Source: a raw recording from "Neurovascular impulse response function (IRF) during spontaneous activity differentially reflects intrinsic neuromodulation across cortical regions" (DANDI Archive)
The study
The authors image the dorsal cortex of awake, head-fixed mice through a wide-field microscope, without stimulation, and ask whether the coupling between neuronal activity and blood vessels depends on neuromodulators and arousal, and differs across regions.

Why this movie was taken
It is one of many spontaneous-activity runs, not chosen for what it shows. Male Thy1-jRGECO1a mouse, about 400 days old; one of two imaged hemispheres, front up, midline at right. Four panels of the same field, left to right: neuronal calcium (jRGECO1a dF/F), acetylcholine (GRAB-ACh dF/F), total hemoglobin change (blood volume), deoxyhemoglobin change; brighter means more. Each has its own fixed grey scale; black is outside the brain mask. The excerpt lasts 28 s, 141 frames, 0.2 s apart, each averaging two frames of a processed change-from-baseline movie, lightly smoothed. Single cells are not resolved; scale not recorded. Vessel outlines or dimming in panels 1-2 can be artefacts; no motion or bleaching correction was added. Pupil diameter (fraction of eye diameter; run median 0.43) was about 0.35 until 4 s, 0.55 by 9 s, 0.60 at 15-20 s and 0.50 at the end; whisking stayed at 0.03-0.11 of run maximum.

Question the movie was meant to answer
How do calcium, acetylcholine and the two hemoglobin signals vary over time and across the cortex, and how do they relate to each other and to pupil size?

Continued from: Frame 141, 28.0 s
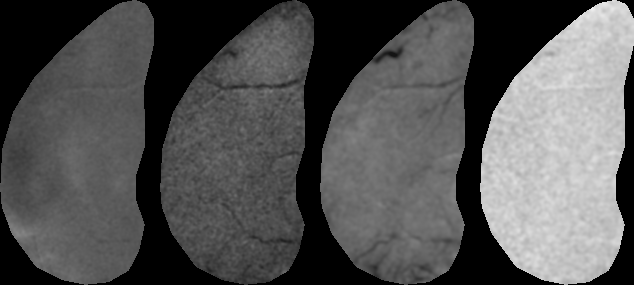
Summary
Cortical excitatory neurons fire in shifting regional pools. Arteries adjust inflow, tissue extracts oxygen and veins drain the blood, while cholinergic axons release acetylcholine more broadly. At low arousal, lateral bursts near 0.2 and 3.4 s each gained a small lateral blood-volume rise within about a second, and between them volume fell across the whole hemisphere. As the pupil dilated after 4 s, acetylcholine rose and posteromedial neurons activated strongly, holding medial calcium near 12-13% from about 5.2 to 6.8 s. Blood volume began to rise broadly at 4.6 s and medially by 5.0 s; midline surface vessels, probably pial arteries, stayed full beyond the firing, while deoxyhemoglobin washed out widely. A somatosensory-medial burst ended by 8.2 s; deoxyhemoglobin then returned to baseline in tissue and filled the anterior vein by about 10.6 s. Thereafter lateral and medial activity often alternated, and acetylcholine fluctuated without an equally large hyperemia. Extraction was high again at 20.6-21.6 and 25.4 s, easing by 28.0 s. Some abrupt changes, notably at 5.0, 7.8 and 18.8 s, probably include motion or recording artefact.

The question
Partly. Calcium varied fastest and most regionally; acetylcholine and deoxyhemoglobin varied more broadly. Blood volume was mostly shared, except around the midline. Coupling was clearest there: volume trailed medial calcium by 0.8-1.0 s, although its first, broad step at 4.6 s came too early to be local. Most lateral bursts from 12 to 24 s (such as 12.0, 16.8 and 23.8 s) gained no distinct volume patch. Weak local coupling persisted, because after 12 s regional calcium relative to the hemisphere still preceded regional volume by 0.6-1.0 s (r about 0.4-0.5). Deoxyhemoglobin often opposed volume (5.6, 14.4 s), but not always (18.8 s). Tissue and vein deoxyhemoglobin changed nearly together, with a clear tissue-to-vein or lateral-to-midline delay only at times (8.4-10.6 s). Acetylcholine rose with early dilation, then fell after 6.8 s while the pupil widened, and rose at 27.6 s with a smaller pupil. Vessel contamination, motion, clipped signal at the hemodynamic peaks and having one main arousal episode prevent firm conclusions about neuromodulatory control.

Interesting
1. Lateral bursts are often followed by lateral silence and medial activity (3.4-4.6, 16.8-18.0, 26.8-27.6 s). This could reflect reciprocal inhibition or alternating thalamic drive. It is not strict: both regions were active at 19.0-19.4 s, and after 11 s their calcium was uncorrelated at zero lag. Confidence is moderate in the sequence, and the mechanism is unknown. Test with lagged correlations over full runs, then silence lateral cortex or its thalamic input.

2. Lateral bursts at a small pupil (0.2 and 3.4 s) gained 0.5-0.7 uM of volume relative to the hemisphere; bursts at 12.0 and 16.8 s, similar to the 3.4 s burst in calcium contrast but at a wide pupil, gained 0.2 uM or less, and one at 25.4 s, as the pupil shrank, about 0.3 uM. Arousal may weaken local coupling, or shared vascular swings may hide it. Confidence is low, because there are few bursts. Test with identical optogenetic pulses in lateral cortex at small and large pupil, imaging arteriole diameter.

3. After 12 s, fast acetylcholine jumps (12.2, 16.0, 17.8, 22.8, 27.6 s) coincided with medial calcium (r about 0.8), not with frontal or lateral calcium, and were largest frontally. At 1.6-2.8% they exceed the crosstalk expected if jRGECO1a supplies 3-9% of the signal, as in a similar system [PMC11177117]. Basal forebrain release and medial activation may share a trigger that pupil size misses, such as small movements. Confidence is moderate, because motion is not excluded. Test with an acetylcholine-insensitive GRAB mutant, an isosbestic control, and imaging or silencing of cholinergic axons.

